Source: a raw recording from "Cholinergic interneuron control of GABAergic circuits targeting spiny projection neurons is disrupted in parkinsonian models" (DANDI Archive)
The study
Cholinergic interneurons release acetylcholine in the striatum, where it acts on GABAergic interneurons that regulate spiny projection neurons. The authors compare this circuit in healthy and parkinsonian mice, using brain slices and simulations.

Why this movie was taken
It is one of many repeated trials, in control and Parkinson's-model mice, made to measure electrically evoked acetylcholine release. This is a model mouse (male C57BL/6; keyword dopamine depletion, exact model not stated), mouse 2, slice 1, field 5, trial 1, in a live 280 µm sagittal slice. No drug is named. Two-photon imaging (920 nm) shows GRAB-ACh3.0, a membrane sensor that brightens on binding extracellular acetylcholine. Left: fluorescence. Right: dF/F against the 3 s before the pulse, -20% (black) to +150% (white). The scanned disc is 50 µm across; corners and central dot are unscanned. 233 frames cover 0 to 11.92 s, about 19.5 per second. One electrical pulse is logged at 4.95 s, from a bipolar electrode outside the field. Three-frame and spatial smoothing blur fast or fine changes; flicker is photon noise; motion and bleaching are uncorrected. No cells are labelled.

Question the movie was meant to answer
Does the acetylcholine signal in this field change around a single electrical pulse, and if so when, where, by how much and for how long?

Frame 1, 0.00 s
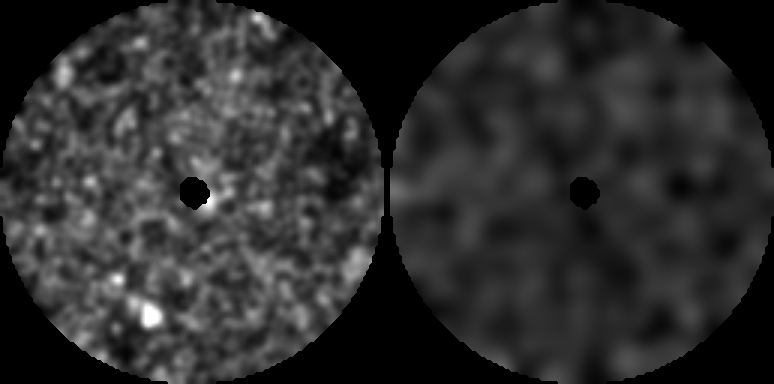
The tissue is striatal neuropil, a dense felt of axons, dendrites and glial processes kept alive in a slice from a Parkinson's-model mouse. From other work, cholinergic interneurons make up only about 1-2% of striatal neurons, but their large axonal arbors supply most of the local acetylcholine (PMC6220583). They are autonomous pacemakers (PMC9142149), and acetylcholinesterase quickly breaks down what they release. The acetylcholine acts on nicotinic receptors, including those on GABAergic interneurons, and on muscarinic receptors, so it can shape spiny projection neuron output. GRAB-ACh3.0, built on a muscarinic receptor, reports acetylcholine reaching the membranes that carry it. The coming pulse should depolarise axons directly, testing how much transmitter they can release and how fast it is cleared, whether or not the interneuron cell bodies are nearby.

For now the field is unstimulated, about 5 s before the pulse. Sensor-bearing membranes form a fine grain throughout the disc, with darker gaps that may be unlabelled cell bodies, fibres or vessels. The few intense spots could be strongly expressing processes or autofluorescent material. The dF/F is patchy and averages about 8% above the later baseline, with no clear release site; a lift this even suggests sensor that has not yet bleached rather than local release. Because dF/F is relative, it cannot show how much tonic acetylcholine is already present.

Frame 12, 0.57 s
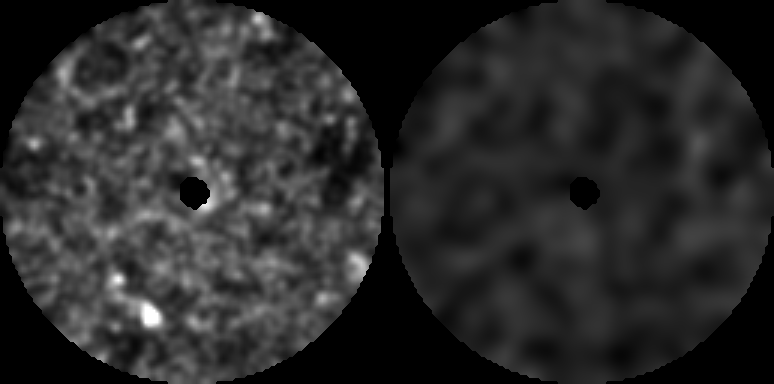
The striatal neuropil stays unstimulated, and no acetylcholine release stands out over this half second. Faint dF/F patches reshuffle from frame to frame instead of rising at one site and decaying there, so they still fit photon noise better than transmitter release. The sensor signal as a whole slips from about 8% to 5% above the later baseline. So smooth a loss across the field is probably bleaching as the scan begins, although a small fall in tonic acetylcholine would look alike. The intense spots and dark gaps hold their places, so the tissue itself is steady.

The lack of transients does not mean the cholinergic axons are silent. Interneurons firing on their own could maintain a steady acetylcholine level that is already part of the baseline, or release small amounts that cholinesterase removes before they exceed the noise. In the upper left, sensor-bearing membrane partly outlines a rounded dark gap about 7 µm wide, which is probably an unlabelled cell body or a cross-cut fibre bundle; its identity cannot be settled here.

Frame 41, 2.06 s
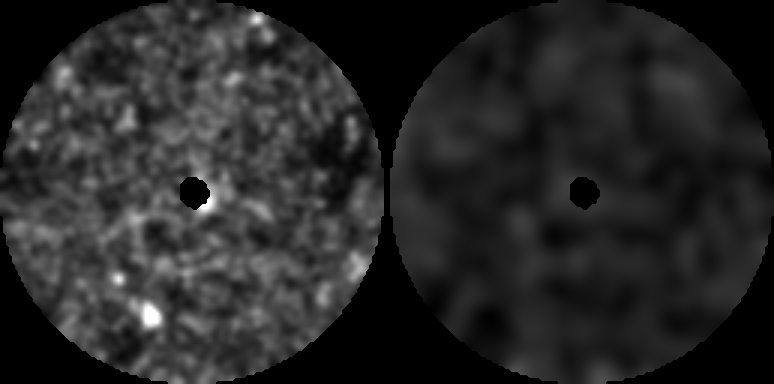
The striatal neuropil remains unstimulated, and no acetylcholine transient stands out over these 1.5 s. Faint dF/F patches come and go at the upper right, but they shift between samples and look no stronger than patches elsewhere, so they do not mark a release site. Spontaneous firing by cholinergic interneurons could still go undetected if each release is small, or if many axons together hold a steady level.

The sensor signal keeps sliding, but ever more slowly: from about 5% above the later baseline at 0.6 s to about 1-2% at 2 s. Other recordings of this study, from control and model mice alike, begin with the same decline, so early bleaching of GRAB-ACh3.0 is likelier than a real fall in acetylcholine. It could later pass for, or hide, a slow response of a few percent.

The membrane rim around the upper-left gap is less distinct, so the earlier outline was probably partly noise, but the gap itself stays at under half the brightness of the surrounding neuropil and is a real sensor-poor structure.

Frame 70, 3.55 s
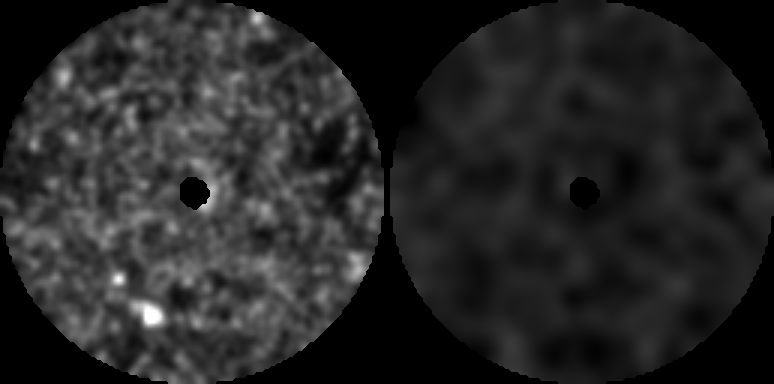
The striatal neuropil stays at rest, with no acetylcholine transient over this 1.5 s. Faint dF/F patches appear and vanish between samples without recurring at one site or spreading from it, so they still fit photon noise. Spontaneous firing by cholinergic interneurons, if present, is not producing a synchronous rise in acetylcholine large enough for GRAB-ACh3.0 to reveal across this field.

This interval lies inside the dF/F baseline, so an average near zero is partly built in. Within it the signal still slides by only about 1-2%, the tail of the earlier decline, and probably the last of the fast bleaching. Release and breakdown are therefore either nearly balanced, or release is too small to detect. The intense spots and the largest dark gap keep their places, so tissue movement is unlikely to imitate a response. With about 1.4 s left before the pulse, a field-wide rise soon after it would stand out clearly from this activity.

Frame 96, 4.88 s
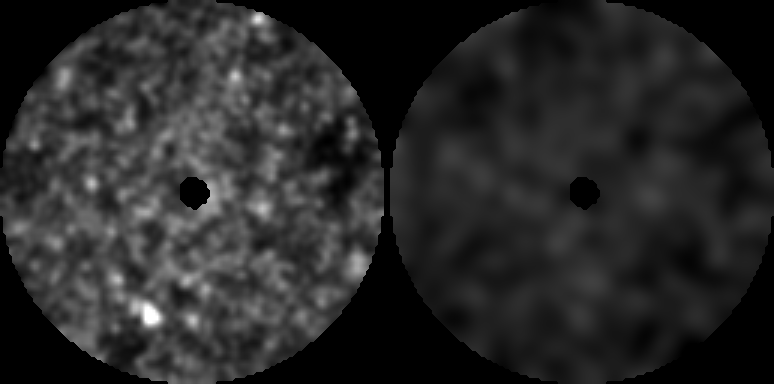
The striatal neuropil is at rest until just before the pulse, with no acetylcholine transient over most of the past 1.3 s. A faint patch toward the left edge at 3.75 s is gone by the next sample, so it gives no good evidence of spontaneous release from a cholinergic axon. At 4.88 s the central neuropil lifts to about 8% dF/F, well outside its earlier flicker of about 1%, while the margin has not moved. This is not release before stimulation: three-frame smoothing mixes in the next frame, during which the pulse is delivered.

The sensor-bearing membranes and the dark gap at the right keep their places, so the tissue enters the test without obvious movement. If the pulse recruits cholinergic axons here, acetylcholine should reach GRAB-ACh3.0 within the next few frames; continued flatness would suggest that few axons were recruited or little transmitter was released.

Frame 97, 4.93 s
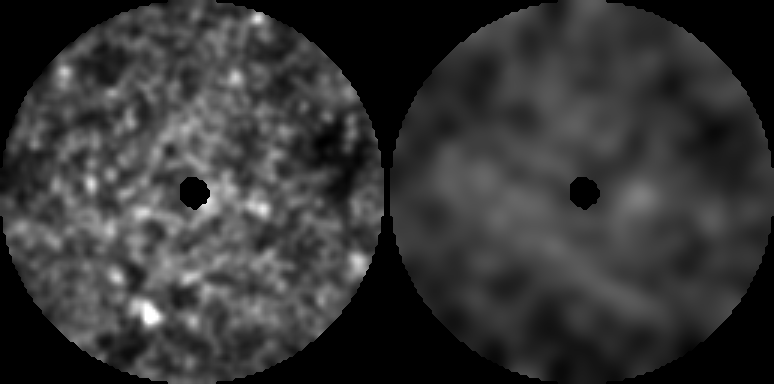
Cholinergic axons in this field have probably begun releasing acetylcholine in response to the pulse. GRAB-ACh3.0 brightens over a broad area within one frame, from near baseline to about 30% dF/F in the central neuropil and 10% near the margin, about 18% on average, with a stronger patch just right of the centre. Earlier flicker never lifted so much neuropil together. The frame begins at 4.93 s and takes about 50 ms, so the logged 4.95 s pulse falls inside it, and the rise does not lead the stimulus.

The lead of the centre over the margin, about 0.04 s, probably comes from the scan and not from acetylcholine spreading outward. Control and other model-mouse recordings show the same centre-first rise, as expected if the centre is scanned last, after the pulse has already acted. The near-simultaneous lift still suggests many release sites recruited at once. The area near the dark gap at the right barely responds, perhaps because sensor membrane is sparse there. The bright spots hold their places, so movement is an unlikely cause.

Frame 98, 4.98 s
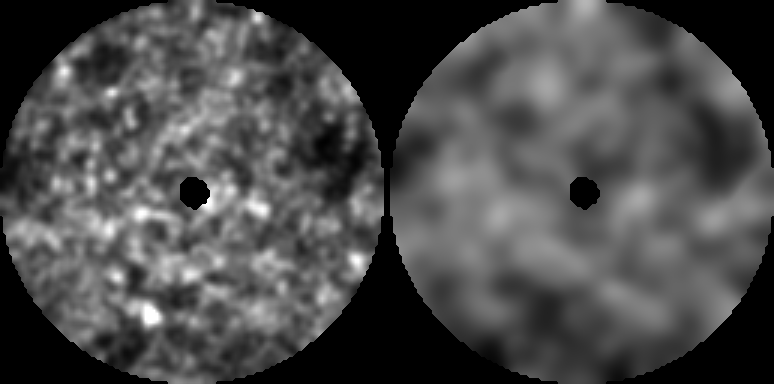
Cholinergic axons throughout this field have now released acetylcholine, and the pulse is the likely cause. GRAB-ACh3.0 more than doubles its response in one frame, to about 44% dF/F on average and 80-90% in the strongest patches. The rise continues from the previous frame and far exceeds the resting flicker, so the evoked response is no longer in doubt. Three-frame smoothing still blurs its true speed and peak.

The central neuropil still leads, at about 50-55% against 36-40% near the margin, but the margin is catching up fast. This order matches the scan sequence seen in other recordings, so it is not evidence of transmitter diffusing outward, and release from many sites remains the simplest reading. The patch right of centre persists, but whether such patches are release hotspots, denser sensor or noise is unresolved.

The dark gap at the right and a smaller one at the left edge stay near baseline. Both are dim in raw fluorescence, so they probably contain little sensor membrane; their weak response does not show that acetylcholine is absent there.

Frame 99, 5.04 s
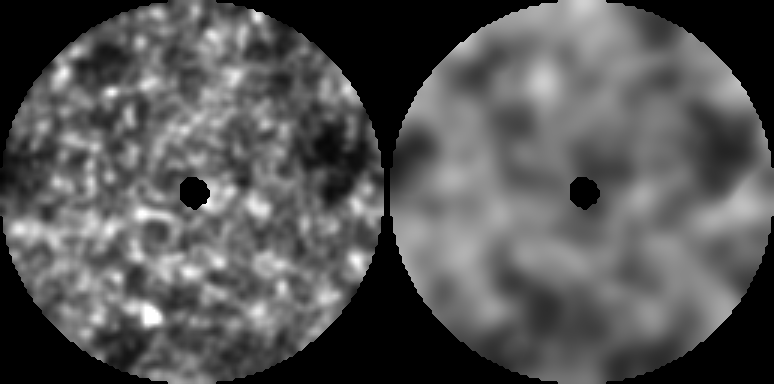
Acetylcholine is still accumulating on the sensor about 90 ms after the pulse, but more slowly than before. GRAB-ACh3.0 climbs from about 44% to 56% dF/F on average, and to 40-70% over most of the neuropil, with the strongest patches near 100%. One pulse should trigger most vesicle release within milliseconds, so this later rise probably reflects acetylcholine spreading briefly between membranes and the sensor's own binding and activation time, plus three-frame smoothing. Continuing release cannot be excluded.

The margin gains most while the centre barely rises, so the response is now nearly even from centre to edge; this fits the scan order already described. Patches at the upper left of centre and just below the right-hand gap strengthen, and the one right of centre still stands well above the average. These are candidates for local differences in release or working sensor. Both dark gaps respond little. The two brightest spots toward the lower left hardly brighten either, so they are probably not acetylcholine-responsive sensor. Over the field as a whole, clearance has not visibly overtaken the rise.

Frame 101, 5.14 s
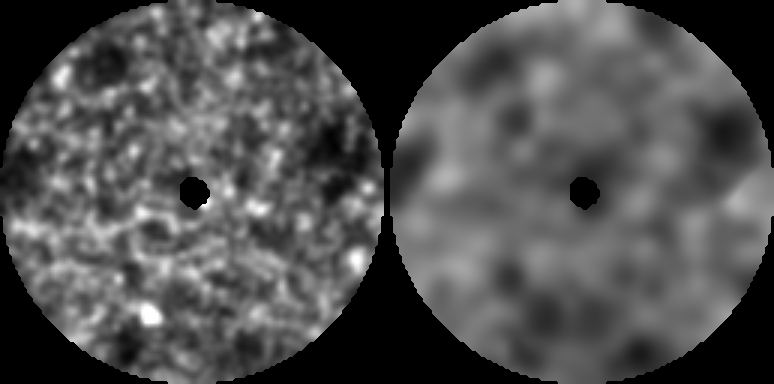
Clearance of acetylcholine now outpaces its arrival at the sensor: the field's response peaked about 0.1 s after the pulse and is falling by 0.2 s. GRAB-ACh3.0 dips slightly at 5.09 s, then falls across the neuropil from about 56% at its highest to 47% dF/F. Acetylcholinesterase and diffusion are probably removing the transmitter; in other striatal slices, inhibiting the enzyme prolongs this sensor's signal without changing its single-pulse peak (PMC13449880). Because the sensor takes time to release acetylcholine, and frames are smoothed, free acetylcholine has probably fallen sooner and further than this signal shows.

The decline is field-wide, with no front retreating from one side, as expected if transmitter is broken down locally throughout the tissue. Patches at the upper left of centre and below the right-hand gap weaken but stay above their surroundings, which favours lasting local differences in release or sensor over noise.

The rounded upper-left gap is distinct again in the same place and responds weakly, modestly reviving the unlabelled cell body or fibre bundle interpretation.

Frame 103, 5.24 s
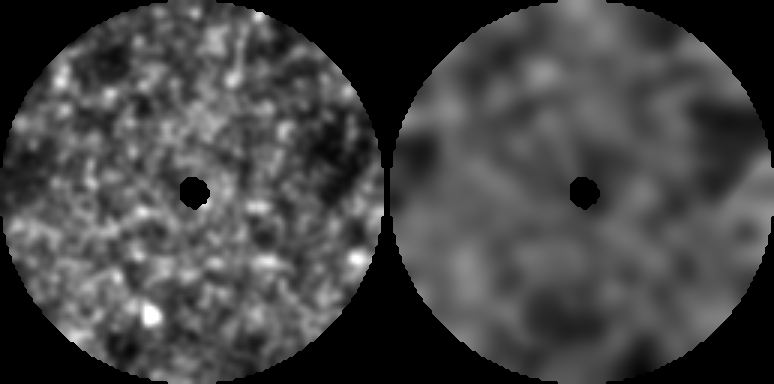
Clearance continues to outrun any remaining release, and the neuropil has lost a little over a third of its peak response about 0.3 s after the pulse. GRAB-ACh3.0 falls from about 47% to 35% dF/F on average, in two equal steps at 5.19 and 5.24 s. No second rise interrupts the decline, so there is no sign of a rebound in cholinergic firing so far. Acetylcholine breakdown and the sensor's own unbinding probably both set this pace, and the movie cannot separate them.

The fall remains field-wide. The patch beside the left-hand gap, which stood out in every frame up to 5.14 s, drops to only a little above its surroundings. It was too lasting to be a single-frame flicker, but its faster fall may still be noise. The patch at the upper left of centre keeps its lead. The low-response area around the right-hand gap looks broader; its sparse sensor makes dF/F noisy there, so this is weak evidence for faster local clearance. Most neuropil is still clearly above rest.

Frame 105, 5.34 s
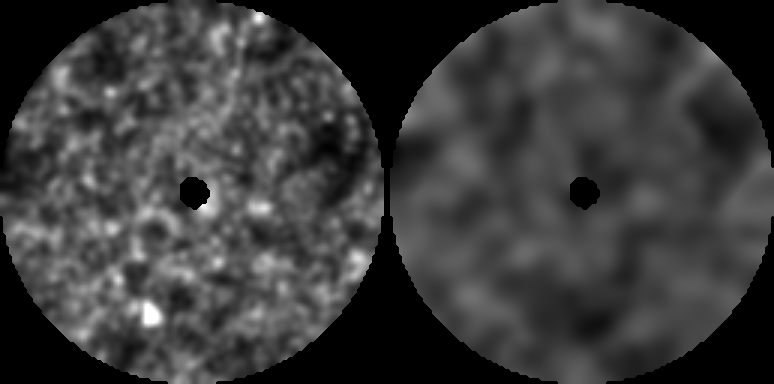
Acetylcholine's effect on the sensor has fallen to less than half its peak about 0.4 s after the pulse. GRAB-ACh3.0 drops from about 35% to 24% dF/F on average, stepping down in both frames. From the peak, the half-decay is about 0.27 s. Acetylcholinesterase, diffusion and the sensor's unbinding probably share in it, so the lifetime of free acetylcholine may be shorter. The steady fall gives no sign of renewed release, although small releases could be hidden in it.

The decline is again field-wide, still favouring local removal over a retreating front. The uneven pattern of the peak survives it: neuropil that responded most then is still at about 35% and neuropil that responded least at about 11%. The patch at the upper left of centre is less conspicuous but still at 38%, and neuropil below the right-hand gap stays raised. Because the pattern outlasts the three-frame smoothing, it reflects lasting local differences in release, clearance or sensor more than photon noise. The low-response area around the right-hand gap has narrowed again, so its earlier broadening was probably noise rather than faster clearance.

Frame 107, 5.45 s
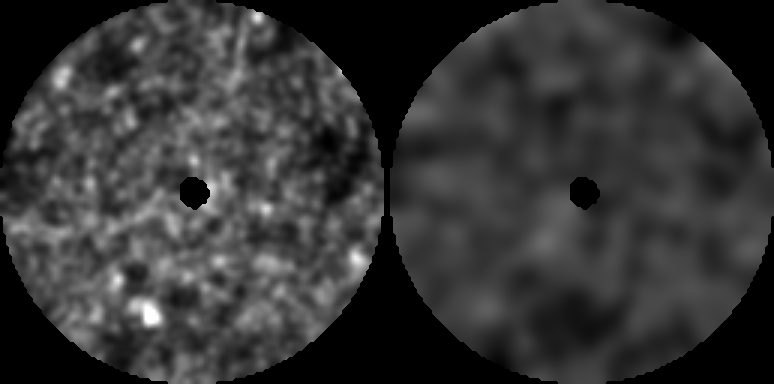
Acetylcholine clearance is well advanced about half a second after the pulse, and the decline is slowing. GRAB-ACh3.0 slips from about 24% to 17% dF/F on average, in smaller steps than before, as expected when removal and sensor unbinding approach the resting level roughly exponentially. Most of the field still sits above rest. With so little signal left, the tail probably reflects the last transmitter leaving the sensor more than fresh release, although weak continuing release or spontaneous interneuron firing could also hold it up.

The peak pattern is fainter but still present: the right-hand gap is at baseline while most neuropil is not, and the places that responded most keep a signal three to four times that of the places that responded least. The patch just below the right-hand gap has faded to the average, but neuropil beside it at the margin stays raised, as does a patch below and left of the centre. A weak-response area near the lower margin is now at baseline. There is no dip below baseline across the field so far, so no sign of a pause in tonic acetylcholine release.

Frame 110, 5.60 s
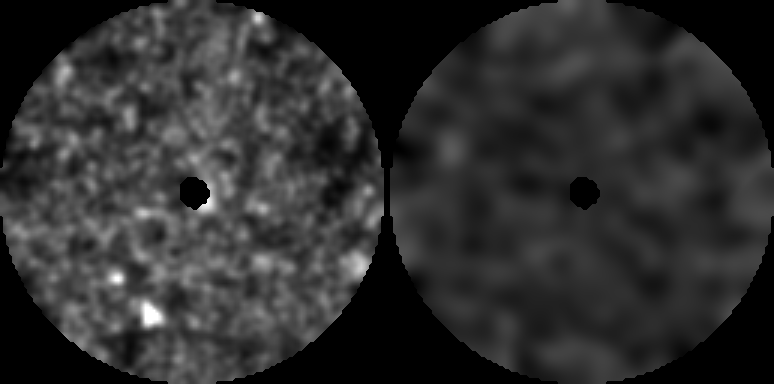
Most of the evoked acetylcholine signal has now gone, about 0.65 s after the pulse, and the neuropil is settling towards rest. GRAB-ACh3.0 falls from about 17% to 9% dF/F on average, in nearly even steps of 2-3% per frame. From the peak onward the fall follows a single exponential with a time constant of about 0.3 s, which fits breakdown and diffusion of one brief release followed by sensor unbinding. No second rise suggests that interneurons fired again together.

The patch below and left of the centre has lost most of its lead. The low area near the lower margin, weak throughout the response, now differs less from its neighbours because they have fallen towards it; it lies close to the bright spot that did not respond, so unresponsive fluorescence may have diluted its dF/F. A small patch near the left-hand gap stands out at 5.55 and 5.60 s, but smoothing makes those frames share data, so it is weak evidence for local release. The field average has not dipped below baseline, so a pause in tonic release is still not evident, although the remaining tail could hide a small one.

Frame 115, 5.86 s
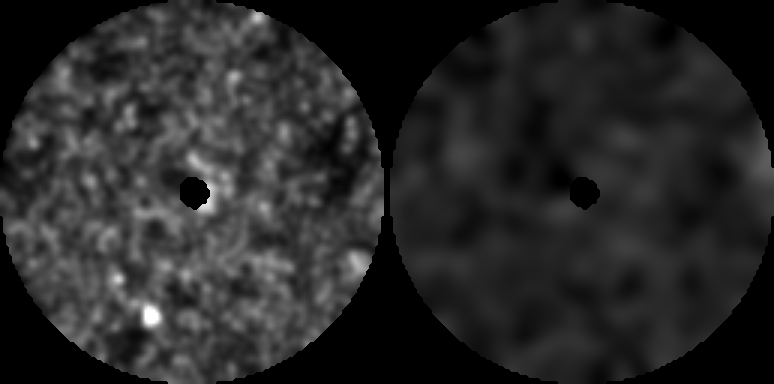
The neuropil has almost returned to its resting acetylcholine level about 0.9 s after the pulse. GRAB-ACh3.0 eases from about 9% to 2% dF/F on average, on the same exponential course as before, though in any one place this is now lost in the flicker. Breakdown, diffusion and sensor unbinding have therefore probably removed nearly all of the evoked signal, and no second rise suggests another synchronous release.

Small patches still come and go. One at the upper-right margin brightens around 5.65-5.75 s, then fades, as noise would. The patch near the left-hand gap weakens and then reappears at about the same place, so a local difference is slightly more plausible, but it remains too faint to call release. Low spots beside the right-hand gap and the centre dip below baseline, yet the field as a whole does not. A pause in tonic cholinergic firing is still not evident, and a small one could go undetected.

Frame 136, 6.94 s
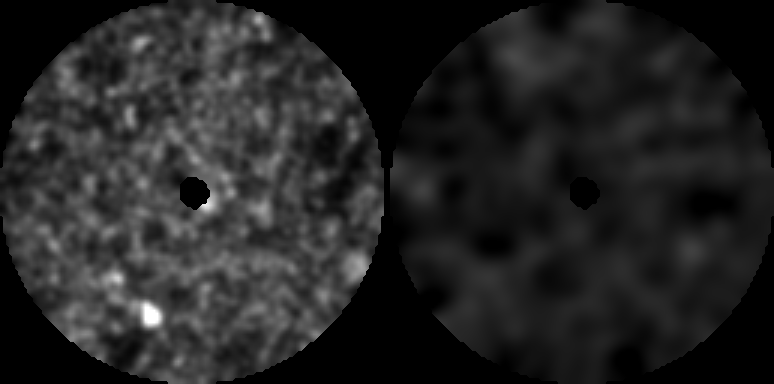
The neuropil has settled back to its resting acetylcholine level by about 2 s after the pulse, and no second release follows. GRAB-ACh3.0 dF/F hovers near zero, with the last few percent of the evoked signal lost into flicker early in the interval. The axons' response was therefore a single brief event, with nearly all its visible signal gone within roughly 1 s. That speaks for effective clearance, but not for whether the axons could release as much again.

At 6.94 s the field looks slightly darker, with several patches below baseline, but this is within the flicker. A synchronous pause in interneuron firing could lower tonic acetylcholine, yet no sustained dip appears; slight bleaching could also mimic one.

Patches near the left edge at 6.58, 6.78 and 6.94 s shift position between samples. Sensor is sparse around that gap, making dF/F noisy, so the local difference I thought slightly more plausible at 5.86 s is now less so.

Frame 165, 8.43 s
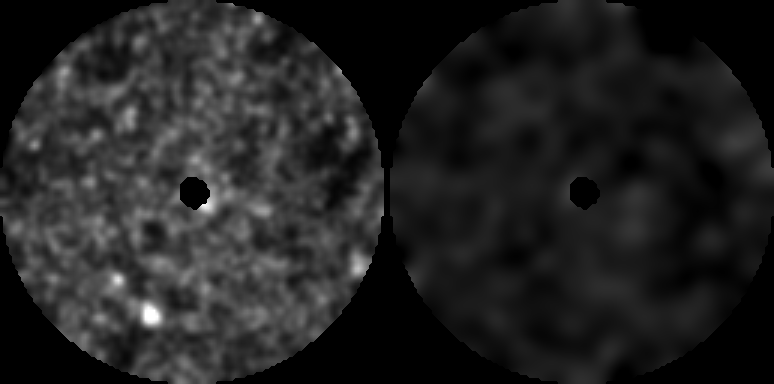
The neuropil shows no late acetylcholine release from about 2 to 3.5 s after the pulse, but its sensor signal steps slightly down and stays down. GRAB-ACh3.0 dF/F slips from about -2% at 6.94 s to between -3% and -4% by 7.2 s and to nearly -5% at 8.43 s, across almost the whole field, while faint patches reshuffle. A lasting fall in tonic acetylcholine could do this. Bleaching or a slight focus shift is at least as likely, because a bright spot that did not respond to the pulse has dimmed too, and another field from this mouse slides by a similar amount at the same time. A brief pause in interneuron firing should have recovered within this interval, so it fits poorly. The absolute tonic level remains unknown.

A small area at the upper-right margin falls further, to about -15% to -20% by 8.17 and 8.43 s, in samples too far apart to share smoothed frames. So local a loss beside a bright process at the edge fits a slight tissue shift or bleaching better than a loss of acetylcholine.

The rounded upper-left gap is clear again in the same place, so it is probably a real sensor-poor structure, still of unknown identity.

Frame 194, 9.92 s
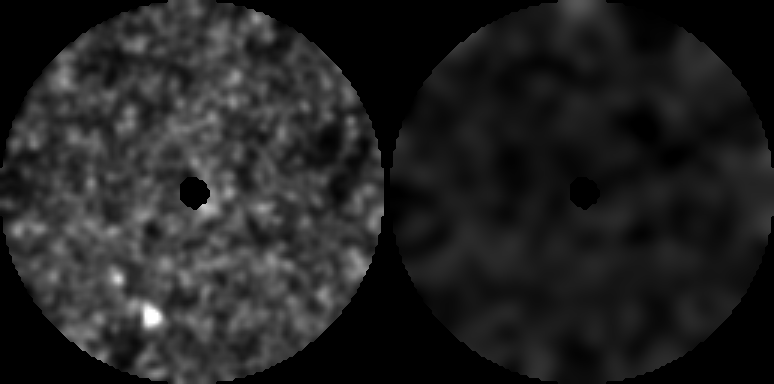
The neuropil shows no delayed acetylcholine release from about 3.5 to 5 s after the pulse. GRAB-ACh3.0 dF/F holds a plateau about 4-6% below the pre-pulse baseline, with no recovery and no further clear decline, while faint patches reshuffle between samples. An offset that lasts this long is too sustained for a single synchronous pause in interneuron firing. Bleaching or a small focus change probably explains it, but a slightly lower tonic release cannot be excluded.

Low spots recur around the right-hand gap at 8.94, 9.40 and 9.92 s but change shape and position. Sparse sensor there makes dF/F noisy, so they probably do not mark local acetylcholine loss. The dip at the upper-right margin flickers in depth but persists on average at about -10% to -15%, which favours a lasting change in the tissue or fluorophore at that edge over passing noise. A patch at the top margin, raised at 8.94, 9.15 and 9.92 s, lies at the scan edge and is only weak evidence for spontaneous release.

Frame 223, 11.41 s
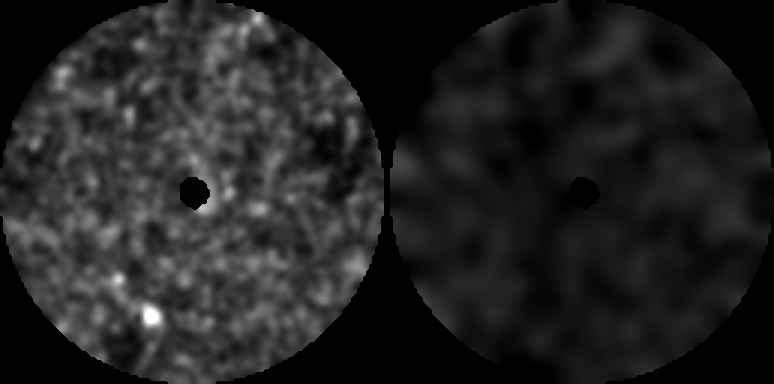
The neuropil stays without delayed acetylcholine release from about 5 to 6.5 s after the pulse. GRAB-ACh3.0 dF/F holds the same plateau, about 4-5% below the pre-pulse baseline. Because the offset neither recovers nor deepens, it does not behave like a pause in interneuron firing, and earlier bleaching or a small focus shift remains the simplest explanation.

A small patch at the right margin, beside the sensor-poor gap, brightens at 11.15 s but has largely faded by 11.41 s. Too few photons or a slight tissue shift there explains it better than spontaneous release. The top-margin patch raised at 9.92 s is also gone, as noise would be.

The cholinergic axons have therefore shown one field-wide release, peaking about 0.1 s after the pulse and nearly cleared by 1 s. This single trial cannot show whether dopamine depletion altered its size or clearance; that needs control slices and repeated trials.

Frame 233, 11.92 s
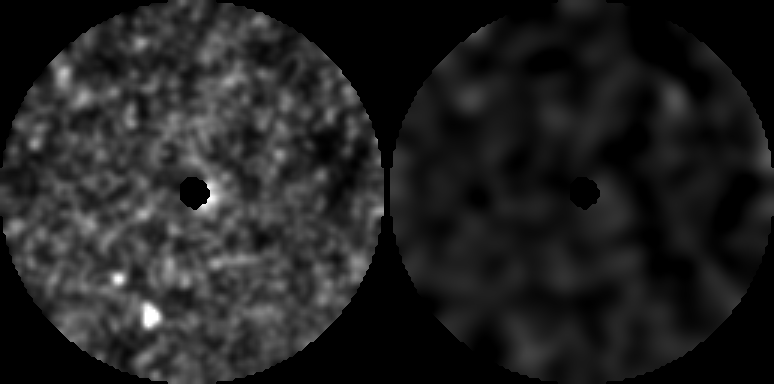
The neuropil shows no delayed acetylcholine release to the end of the recording, about 7 s after the pulse, and no pause that recovers. GRAB-ACh3.0 dF/F remains about 5% below the pre-pulse baseline. At 11.92 s the field looks patchier, with small raised and lowered areas side by side, but the last frame probably has fewer neighbours to average with, so its noise is less smoothed. The negative offset has not clearly deepened since about 8.5 s; bleaching, a small focus shift or a slight fall in tonic release could each produce it.

In this trial, one pulse probably recruited many cholinergic axons, raising the sensor signal across the field to about 56% dF/F on average within 0.1 s. It halved in another 0.27 s and was nearly gone by 1 s. Acetylcholinesterase and diffusion probably ended it, with sensor unbinding prolonging the visible tail. The response was uneven in a pattern that lasted through the decay, so local release, clearance or sensor differs from place to place. The trial cannot reveal the absolute tonic level or which cells hold the sensor.

